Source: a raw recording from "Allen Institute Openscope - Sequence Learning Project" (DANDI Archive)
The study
Head-fixed mice on a running wheel passively watch three 2 s greyscale natural movie clips (A, B, C) while a multi-plane two-photon microscope images four visual cortical areas at two depths each. Random-order sessions come before and after training sessions, in which A-B-C repeats for 50 min, followed by 20 min of random order.

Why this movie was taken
One of many recordings, not chosen for what it shows. Awake male mouse 686381 (123 days, Cux2-CreERT2;Camk2a-tTA;Ai93), one earlier training session, 46 min in, repeats 464-474 of 500. Primary visual cortex, 265 um deep. GCaMP6f in upper-layer excitatory neurons brightens when a cell fires. Left: fluorescence, fixed contrast. Right: same field as dF/F against each pixel's median in this clip, black 0% to white +31%, more smoothed; flickering speckle is noise. 142 frames, 0 to 59.32 s, about 0.42 s apart, each averaging 4 raw frames, so fast timing is blurred. Pixel 1.21 um. Motion-corrected, border cropped; view may be rotated or mirrored. Clip onsets: B -1.3 s, C 0.7, A 2.7, B 4.7, then every 2 s in the same order to B 58.8; no grey screens. Recorded running speed 0-1 cm/s throughout.

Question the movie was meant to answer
Which cells change in brightness, when, and does their activity bear any consistent relation to the clips or their order?

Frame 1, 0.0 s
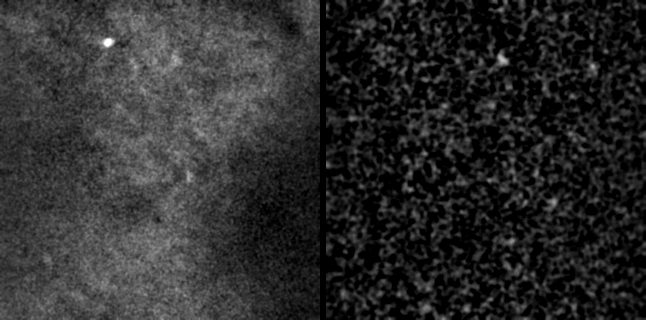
The excitatory neurons here, in upper-layer primary visual cortex, receive visual input relayed through thalamus and layer 4, along with recurrent and feedback input. When one fires, calcium enters through voltage-gated channels and binds GCaMP6f, so fluorescence rises quickly and decays over several hundred milliseconds. In visual cortex generally, such cells fire sparsely, each preferring particular features, so a natural movie should recruit a few at particular moments. After 46 minutes of A-B-C repeats, the question is whether any cell fires reliably with one clip, or whether adaptation, internal state or learned order shapes its response.

At this moment, 1.3 s into clip B in a nearly stationary mouse, the population is mostly quiet. Diffuse fluorescence, probably from dendrites and axons of the neuropil, hides most cell bodies, and the broad dark zones are probably shadowed by overlying vessels. The brightest compact body shows no matching dF/F rise, so it sits near its own median; it may hold much indicator or have raised resting calcium. A fainter cell-sized patch to one side of it is modestly above its median, the best candidate for recent firing, while the enlarged region shows little beyond speckle. One frame cannot tie that patch to clip B.

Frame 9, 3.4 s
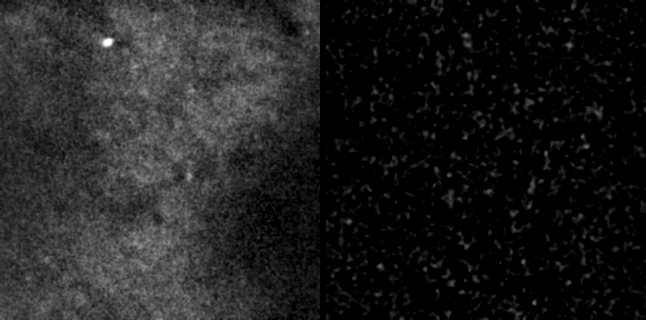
Excitatory neurons fire briefly at both ends of clip C. The clearest pair lights at 0.8 s, one cell near the field edge beyond the brightest body and one in mid-field, and both have faded by 1.3 s. This is only 0.1 s after C begins, so with cortical delay the drive is more likely late B than C's first image.

A weaker cell, near the edge of the brighter neuropil on the side away from the brightest body, is absent at 1.7 s, rises above its median by 2.1 s (1.4 s into C), is still raised at 2.9 s just after A begins, and has nearly faded at 3.4 s. That fits a short burst followed by GCaMP6f decay, so the glow early in A is probably a tail of activity begun in C. A second small patch, across the field at 2.1 s, is less certain. The candidate from the first note had gone by 0.4 s, consistent with a transient that was ending.

Diffuse signal is now below its median across most of the field. Synchronous neuropil input may have waned, though a slight focus shift or darker screen light could do the same. With one pass through C, clip preference or sequence effects cannot be judged.

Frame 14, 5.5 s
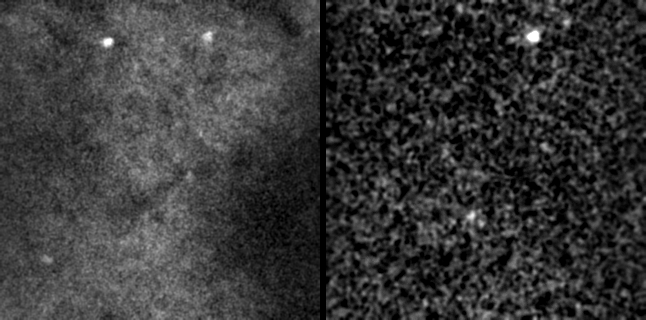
Small groups of excitatory neurons are firing in brief, separate bursts, as sparse coding of a changing scene would predict. Two neighbouring cells in the bright neuropil beside the large shadow rise together at 4.2 s, 1.5 s into A, as diffuse signal around them also increases. Shared local or visual input could drive both. They remain raised at 4.6 s, when a third cell far across the field joins, and all three are back near their medians at 5.0 s, just after B begins.

By 5.5 s, 0.8 s into B, another cell level with the brightest body has risen strongly, with a weaker patch near mid-field. Diffuse signal is now up across most of the field, probably from broader synaptic drive or arousal; its reversal so soon after the earlier dip makes steady focus drift a poorer explanation. The brightest body stays unchanged. Whether these cells prefer A or B depends on later repeats.

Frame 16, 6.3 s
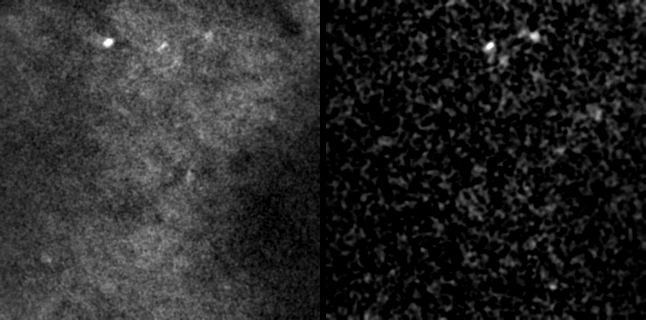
Activity has probably passed from one excitatory neuron to another within the same showing of B, as expected if each cell responds to different moments of the clip. The cell that rose by 5.5 s is still strongly raised at 5.9 s, 1.2 s into B, then drops to a modest level by 6.3 s. It may have fired more than one burst, because GCaMP6f would usually fade noticeably in 0.4 s, but the dF/F scale is saturated there, so an early decline could be hidden. By 6.3 s, 1.6 s into B, a new cell between it and the brightest body has brightened, with a weaker patch beside it that may be a neighbour or a process. The two cells lie nearly 60 um apart, so they are distinct neurons. The mid-field patch had already faded by 5.9 s.

Diffuse signal falls in a single step from about 5% above its median to about 1% above it. Shared neuropil drive may have dropped, or the screen may have dimmed. The new cell brightens against this falling background, so the diffuse change cannot explain it.

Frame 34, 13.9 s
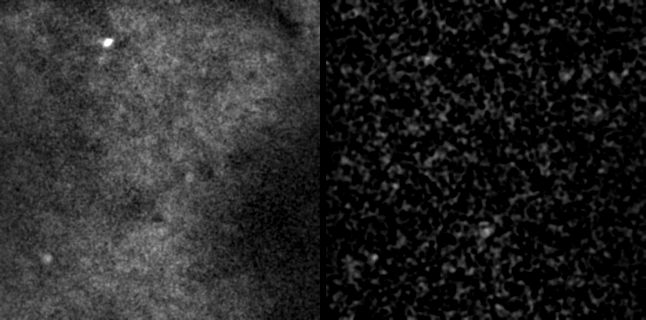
One excitatory neuron probably fired repeatedly across the change from A to B. This cell, in sparse tissue far from the brightest body, is near baseline at 8.8 s as A begins, strongly raised at 10.1 s (1.4 s into A), peaks at 10.5 s and is still bright at 11.4 s, 0.7 s into B. A single burst should have faded substantially by then, so renewed or sustained spiking fits better. By 12.6 s it is much weaker, and it is almost back to its median by 13.9 s. It is the same cell that flashed briefly late in the first A, at 4.6 s, so this is its second late-A response, far longer than the first.

A cell immediately beside the brightest body also repeats: it fires at 7.2 s and again at 13.5 s, 0.5 and 0.7 s into C. Other responses do not return. The pair that rose 1.5 s into A shows no matching rise at 10.1 s, and the cell strongly raised 0.8 s into B is quiet at 11.4 s, so their firing may depend on fluctuating excitability as well as the image.

Diffuse signal drops sharply at 12.6 s, late in B, and recovers by 13.9 s. A fall late in B also followed the first early-B rise, but the dip early in A argues against a purely B-linked cause.

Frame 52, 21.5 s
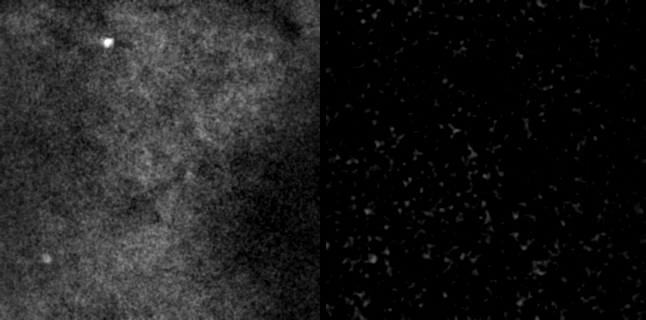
One excitatory neuron probably fired repeatedly across the change from A to B again. It is the same cell in sparse tissue as on the previous A pass, with a similar course: near its median at 15.1 s (0.4 s into A), strongly raised by 16.4 s, on a plateau from 16.8 to 17.7 s (B onset to 1.0 s into B), and still strong at 18.9 s as C begins. Glow lasting over 2 s needs continued spiking rather than one burst. This is the best candidate so far for a clip- or transition-related response, though two long responses could coincide by chance, and the first A drew only a brief flash.

A second cell, about 18 um away, fires as it fades, at 20.2 s (1.5 s into C), and is nearly quiet by 21.5 s, when the A-to-B cell is still faintly raised. Local excitation may link them, but different visual preferences would suffice.

Diffuse signal is low early in A at 15.1 and 21.5 s, as at 3.4 s, and high mid-B at 17.7 s. That may be clip-driven neuropil input, although screen light leaking into the detector could mimic it.

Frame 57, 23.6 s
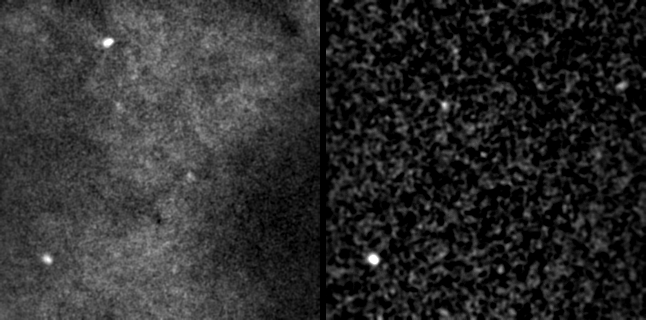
One excitatory neuron fires around the change from A to B for the fourth A pass running, the first having been only a brief flash, which strengthens the case that its activity is tied to the clips. It is the same cell in sparse tissue. It is barely raised at 21.9 s, clear by 22.3 s (1.6 s into A) and saturates the dF/F scale at 22.7 s as B begins. Because the rise starts before B, B's first image cannot be the trigger. Late-A content probably drives it, but learned anticipation of B would look the same in a fixed order. Its raw fluorescence then sags slightly yet stays strong at 23.6 s, so spiking probably continues into B.

A mid-field cell flashes at 23.1 s, 0.4 s into B, and has largely faded by 23.6 s. A weaker patch nearer the brightest body persists through both times.

Diffuse signal is again high in early to mid-B, as at 5.5 and 17.7 s, supporting a clip-linked component, neural or from screen light.

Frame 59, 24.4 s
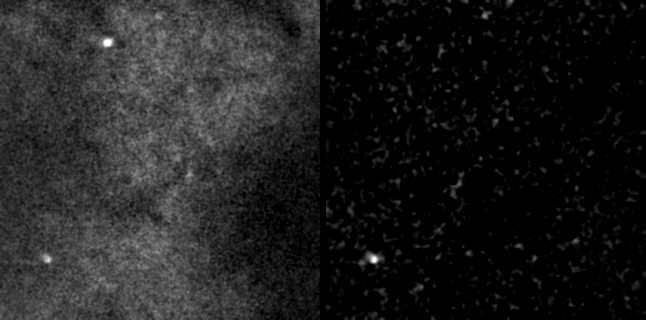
A second excitatory neuron fires briefly in mid-B while the A-to-B cell winds down. At 24.0 s, 1.3 s into B, a cell near the field edge beside the brightest body appears in the raw fluorescence and saturates dF/F; by 24.4 s only a faint trace remains. A short spike burst with fast GCaMP6f decay fits, though the simultaneous dip across the field may exaggerate the fall. The A-to-B cell fades in raw fluorescence but stays above its median, so its spiking has probably slowed or stopped. Its patch now spreads sideways, perhaps from its neighbour starting to fire or a small tissue shift. Weaker mid-field patches at 24.0 s are gone by 24.4 s.

Diffuse signal collapses in one step at 24.4 s, 1.7 s into B, as it did late in B at 6.3 and 12.6 s. This recurrence favours a clip-locked drop, from waning neuropil input or dimmer screen light, over random axial motion.

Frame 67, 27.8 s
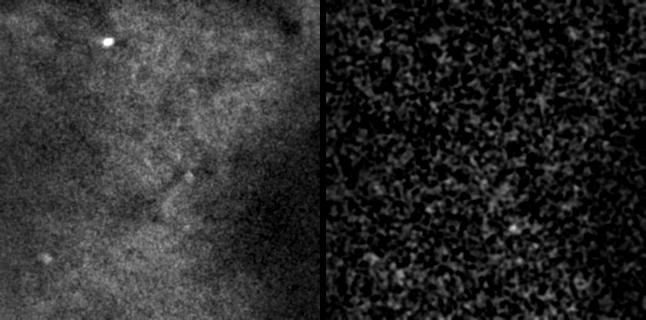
The neuron tied to the A-to-B change keeps firing through most of clip C. It brightens again at 24.8 s as C begins, weakens by 25.7 s, strengthens at 26.1 to 26.5 s (1.4 to 1.8 s into C), then is fading by 27.3 s. Such rebounds need fresh spikes, so my last note's suggestion that spiking had stopped was premature. The glow stays centred on this cell, not on the neighbour 18 um away that fired late in the previous C, so the late-C activity is not that cell's repeat. Activity extending this far beyond B also means the cell is not selective for one clip change.

Other neurons join early in C. A cell about 50 um away in the same sparse tissue fires at 24.8 s and has faded by 25.7 s; its rise at C onset probably reflects late-B input, given cortical delay. A mid-field cell then saturates dF/F at 25.2 s, 0.4 s into C, and is weak by 25.7 s, a short burst that could follow late-B or first-C images.

Diffuse signal is slightly high in early to mid-C, low from late C into early A, then rises by 27.8 s; the early-A low recurs.

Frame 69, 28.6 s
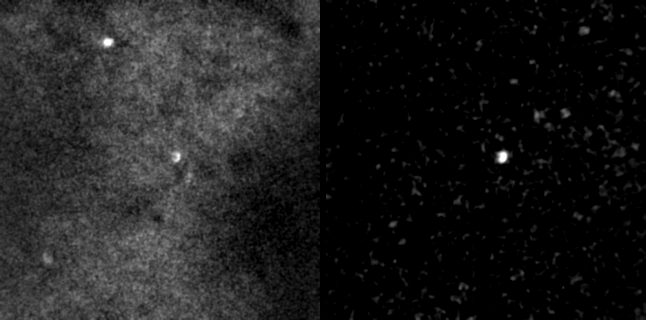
A mid-field excitatory neuron fires late in A, while the A-to-B cell seems to miss its expected start. The mid-field cell is not distinct at 27.8 s, saturates dF/F at 28.2 s (1.5 s into A) and stays strong at 28.6 s, just before B, so B cannot be its trigger. Its soma stands out in raw fluorescence, finally with a brighter rim, as expected if GCaMP6f is largely excluded from the nucleus. Late-A input is a plausible drive, but it gave no comparable response on earlier passes.

The sparse-tissue cell shows no clear rise by 1.9 s into A, although it was evident by 1.4 to 1.9 s on the previous four passes. Its response is therefore delayed or unreliable, as changing excitability or adaptation could allow.

Diffuse signal falls to about 3% below its median just before B. It was also below its median at the end of the four earlier A passes, so this fits the clip-linked pattern rather than contradicting it. The mid-field cell brightens while its surroundings dim, so its rise is local.

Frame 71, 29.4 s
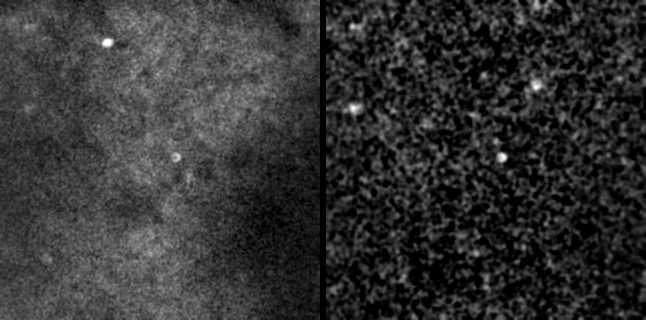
The mid-field excitatory neuron is winding down as other cells start firing in early B, so the active group is changing within the clip. Its dF/F stays saturated at 29.0 s, 0.3 s into B, then shrinks by 29.4 s, while its soma fades to a dim ring around a darker nucleus. The surrounding signal is rising, so this fall is the cell's own calcium decay; the long plateau suggests it spiked repeatedly from late A into about B onset.

At 29.4 s, 0.7 s into B, two other cells rise together, one near the field edge and one in the bright neuropil, with a weaker patch nearer the brightest body. Early-B input could drive both, but I cannot match them securely to cells seen on earlier B passes.

The sparse-tissue A-to-B cell still shows no clear rise, though it was strong 0.7 to 1.0 s into B on the three previous passes. It therefore probably skipped this pass rather than responding late. Diffuse signal again climbs in early B, restoring some support for a clip-linked component.

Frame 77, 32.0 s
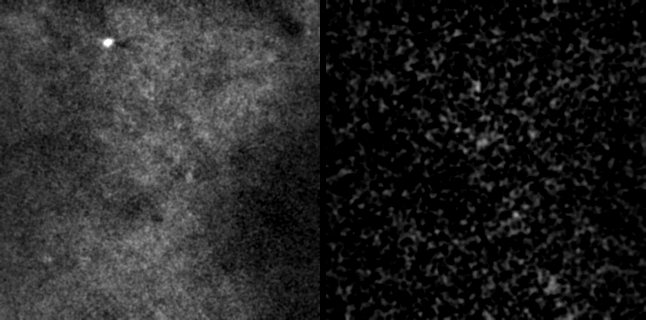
An excitatory neuron in the bright neuropil, level with the brightest body, fires briefly late in B. It is absent at 29.9 s, saturates dF/F at 30.3 s (1.6 s into B), and is nearly gone at 30.7 s as C begins. It occupies the same site as the cell that lit at 6.3 s, at the same moment of B, so it is almost certainly the same neuron. Late-B content may drive it, but it was silent on the three passes between, so the response is intermittent at best.

The three cells raised at 29.4 s fall to about half or less by 29.9 s, a pace that GCaMP6f decay after a short burst can explain. The brightest body also rises modestly from 29.9 to 31.1 s, beyond the increase around it, so it may not be entirely silent. In C, only weak patches appear, and the A-to-B cell stays at baseline.

Diffuse signal stays high from 0.7 s into B until 0.8 s into C, with only a shallow dip late in B, and nears its median by 32.0 s. The early-B rise has now come on all five complete B passes, but the size of the late-B fall varies.

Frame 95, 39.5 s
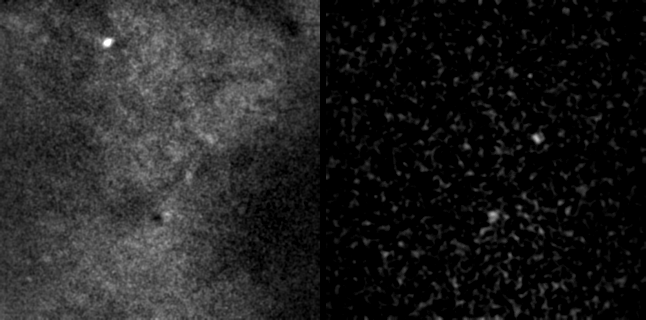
Excitatory neurons keep firing one or two at a time in short bursts, while the A-to-B cell shows no response for a second pass. The strongest early event is a cell at the neuropil edge near the large shadow. It saturates dF/F at 32.4 s, 1.6 s into C, stays saturated at 32.8 s as A begins, and fades by 33.7 s, so its glow early in A is a tail of late-C firing. A weaker patch within about 6 um of it returns at 39.5 s. In late A, at 34.5 s (1.8 s into the clip), a cell nearby in the bright neuropil saturates dF/F with a ring-like soma, and it is gone by 35.8 s.

From 35.3 to 36.6 s, 0.6 to 1.9 s into B, a cell beside the brightest body fires. At 38.3 s, 1.6 s into C, the neighbour of the A-to-B cell flares and is gone by 39.5 s. This is the same neuron that fired 1.5 s into C at 20.2 s, so it is a late-C candidate, though it missed the two passes between. The A-to-B cell itself stays flat, and the two are clearly separate here.

Diffuse signal is again high in early to mid-B and low early in A, supporting a clip link.

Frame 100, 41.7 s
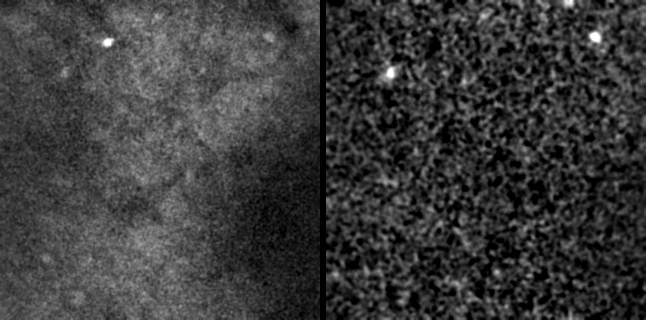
Two well-separated excitatory neurons fire together in mid-B, one beside the brightest body toward the field edge and one across the field near the dark vessel. The first is not distinct and the second only faint at 41.2 s, 0.5 s into B, but both saturate dF/F and appear in raw fluorescence at 41.7 s; a third patch is cut off by the border. Shared visual input could drive such distant cells without direct coupling. The cell beside the brightest body is the one that fired from 0.6 to 1.9 s into B on the previous pass, which makes it a B candidate. It lies over 130 um from the cell that flashed at 24.0 s, so that event does not belong to it. The vessel-side cell was also raised at 37.4 to 37.9 s, in C, so it is not selective for B.

In sparse tissue, the A-to-B cell is weakly raised at 40.8 s, around B onset: a feeble return at its usual moment, far below its earlier strength.

Diffuse signal is lowest at 40.8 s, then climbs in two steps, repeating the early-B rise.

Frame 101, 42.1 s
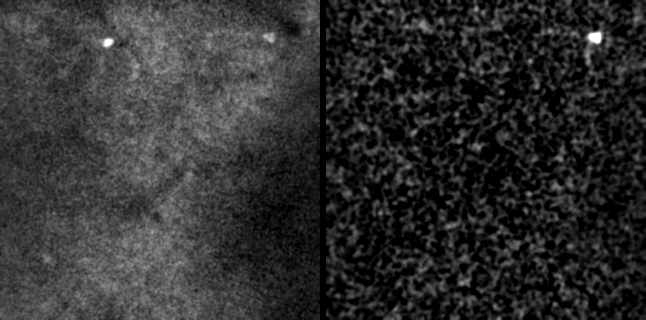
The two excitatory neurons that lit together in mid-B now part ways, so any drive they shared did not hold them together for long. The cell beside the dark vessel keeps firing or has fired again by 42.1 s, 1.4 s into B: its soma brightens further in raw fluorescence, and its dF/F patch stays saturated while surrounding signal falls. A dimming background cannot create that rise, so fresh spikes are likely, although a shift in focus could also add brightness.

The cell beside the brightest body drops to a faint trace in 0.4 s, and the patch at the border is gone. On the previous B pass this cell stayed raised for over a second, so its burst length varies even though it fired in mid-B both times. The fall is steep for calcium decay alone; the dimmer surroundings account for a little of it, and a small axial shift could add to it. Two consecutive B passes keep it a B candidate, but a weak one, because it was silent on earlier passes.

The diffuse fall again comes in the later part of B, which fits a clip link.

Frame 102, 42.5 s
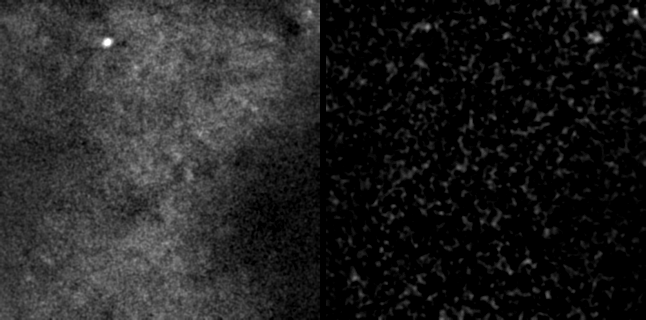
The excitatory neuron beside the dark vessel has probably stopped its burst by 42.5 s, 1.8 s into B. Its dF/F drops from saturated to modest in 0.4 s, and its soma no longer stands out in raw fluorescence. GCaMP6f decay could account for much of this, though a small axial shift could exaggerate the fall. At 42.1 s a faint streak ran from this soma, probably a dendrite sharing the calcium rise; it is now barely traceable.

Beyond the vessel, near the field corner, a small compact patch becomes visible in both raw fluorescence and dF/F. It rises against a darkening background, so a firing cell or process is plausible. The same site was raised at 0.4 s, also 1.7 s into B, so it may respond to late-B content, but only on two of the eight B passes so far.

Diffuse signal falls further just before C, extending the late-B drop. One pass cannot separate waning neuropil drive from dimmer screen light.

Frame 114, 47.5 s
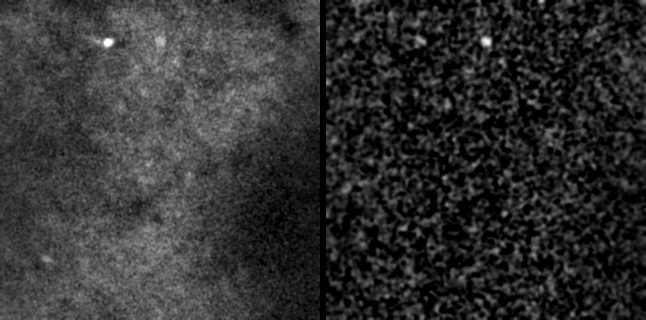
Excitatory neurons fire in turn across late C, A and early B, so different moments of the sequence again recruit different cells. A cell at the neuropil edge near the large shadow brightens by 44.2 s, 1.5 s into C, and has faded by 45.0 s; the same site flashed early in B at 23.1 s, so it is not tied to one clip. A mid-field cell, weakly raised at 45.0 s, saturates dF/F at 45.9 s (1.2 s into A) together with the sparse-tissue A-to-B cell. That cell has returned at close to its usual phase after a gap of about 20 s, but it fades by B onset without its former prolonged activity, so it was neither lost from the plane nor permanently silenced. At 46.3 s another cell near the large shadow fires for about one frame.

By 47.5 s, 0.8 s into B, a cell level with the brightest body fires. It is not the one that was strong there at 5.5 s, which lies nearly 60 um away. It sits about 7 um from the cell lit late in B at 6.3 and 30.3 s, so it may be a touching neighbour of that neuron.

Diffuse signal is low at B onset and high by 47.5 s, repeating the early-B rise.

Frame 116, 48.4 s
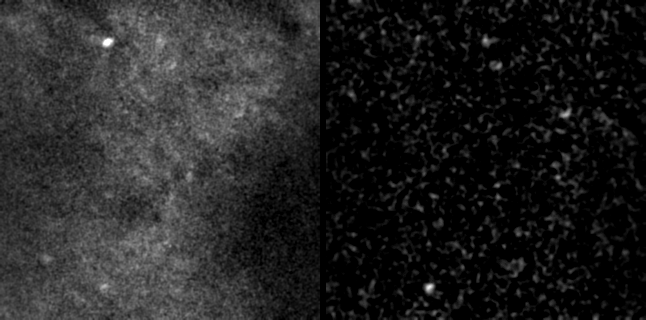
Excitatory neurons hand activity on within B. The cell level with the brightest body strengthens from 0.8 s into the clip to saturate dF/F at 48.0 s (1.3 s), so it probably spiked more than once, then drops to a weak patch by 48.4 s (1.7 s). It shows no clear burst on earlier B passes. The events at 5.9, 24.0, 35.8 and 41.7 s came from other cells tens of micrometres away, and those at 6.3 and 30.3 s from a site about 7 um to one side. This part of the field therefore holds several neurons that each fire in B on one or two passes, rather than one reliable B cell.

A cell in the bright neuropil near the large shadow rises at 48.0 s and is weakening by 48.4 s; it is the ring-shaped cell that fired late in A at 34.5 s, so it does not prefer one clip. Far from the brightest body, another is faint at 48.0 s and strong at 48.4 s, brightening while its surroundings dim, so fresh spikes are likely. It lies over 70 um from the A-to-B cell, which stays quiet.

Diffuse signal falls late in B again, too little to explain the first cell's steep drop.

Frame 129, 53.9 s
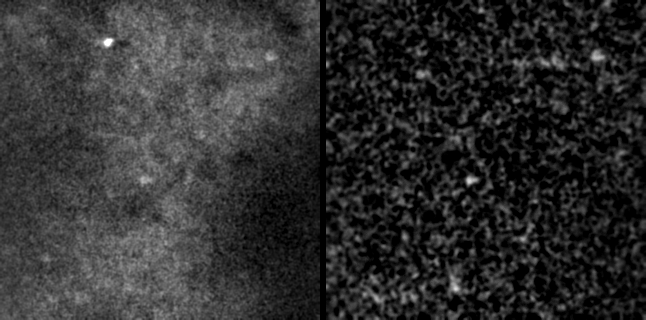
Excitatory neurons fire as a group around the change from C to A, then a different set fires in mid-B. At 50.9 s, just after A begins, at least five separated cells in and around the bright neuropil are raised together, some already visible at 50.5 s. Given cortical delay, late-C input is the likelier shared drive. Most have faded by 51.7 s, and this is one of the largest coincident groups so far.

At 53.9 s, 1.2 s into B, a mid-field cell and one beside the dark vessel both rise in raw fluorescence and dF/F, having been indistinct at 53.0 s. The vessel-side cell lies about 23 um from the one that fired at 41.7 to 42.1 s, so this is a different neuron and not a repeat. The mid-field cell is the one that saturated 1.2 s into A at 45.9 s, so it is not selective for B; it was also faint early in A at 51.3 s.

The cell strong at 48.4 s is only a trace by 49.2 s, consistent with calcium decay after spiking stops. The A-to-B cell stays flat; the weak patch in sparse tissue at 52.2 s lies elsewhere.

Diffuse signal is low at 53.0 s and high by 53.9 s, repeating the early-B rise, though screen light remains possible.

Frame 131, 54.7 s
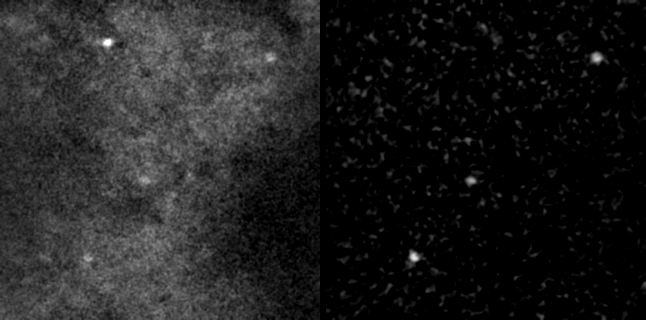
The excitatory neuron beside the dark vessel fires through the second half of B. It brightens from 53.9 s to a peak at 54.3 s, 1.6 s into B, while surrounding signal falls, so it has probably spiked again. It is weaker but still clear at 54.7 s, as B gives way to C. It had no clear burst on earlier passes, including 41.7 s, when a different cell near the vessel fired, so there is no B repeat to claim for it. The mid-field cell fades little, probably from tapering spikes rather than one brief burst.

A third cell, in sparse tissue, is absent at 54.3 s and strong in both dF/F and raw fluorescence at 54.7 s. Given cortical delay, late-B input is likelier than C's first image. It is the same cell that fired as B gave way to C at 24.8 s, so it has now responded at that clip change twice, though not on the four changes between. The cell that rose late in B at 48.4 s lies about 40 um away and is a different neuron.

Diffuse signal drops in two steps, repeating the late-B fall. Because three cells stay bright through it, a field-wide loss of focus is a poor sole explanation; reduced neuropil drive or dimmer screen light would fit.

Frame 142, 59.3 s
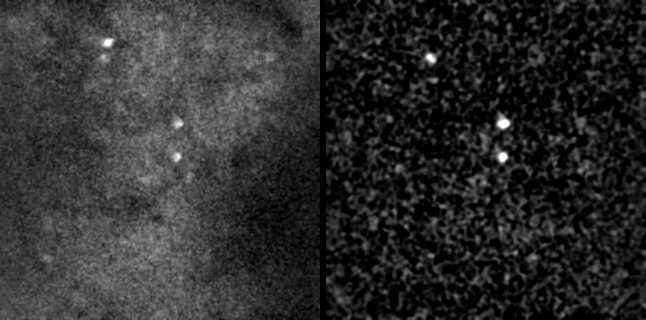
One mid-field excitatory neuron fires in two episodes, so it is not selective for a single clip. It saturates dF/F at 55.5 s (0.7 s into C), is brighter in raw fluorescence at 56.4 s, and is quiet by 57.2 s, early in A. It returns weakly at 57.6 s and is strong from 58.5 s (1.7 s into A) to 59.3 s (0.5 s into B). It is the same cell that fired at 28.2 to 29.0 s, also from late A into B, so that phase repeats, but not on the four passes between. At 55.5 s a second cell in the bright neuropil saturates with it, then fades by 56.0 s.

By 59.3 s a neuron about 40 um away, weak at 58.5 s, also saturates, as does a cell next to the brightest body; late-A or early-B input could drive both. The latter fired early in C at 7.2 and 13.5 s, so it is not a B cell.

The B-to-C cell in sparse tissue is gone by 55.5 s, and the vessel-side cell fades by 56.4 s but is modestly raised again late in A, so it is not selective for B. The A-to-B cell shows no burst on this last pass.

Diffuse signal is low through A and high in early B, the most repeatable pattern here, though screen light remains possible. Single-cell links to the clips look intermittent, and a fixed order cannot separate content from learned sequence.

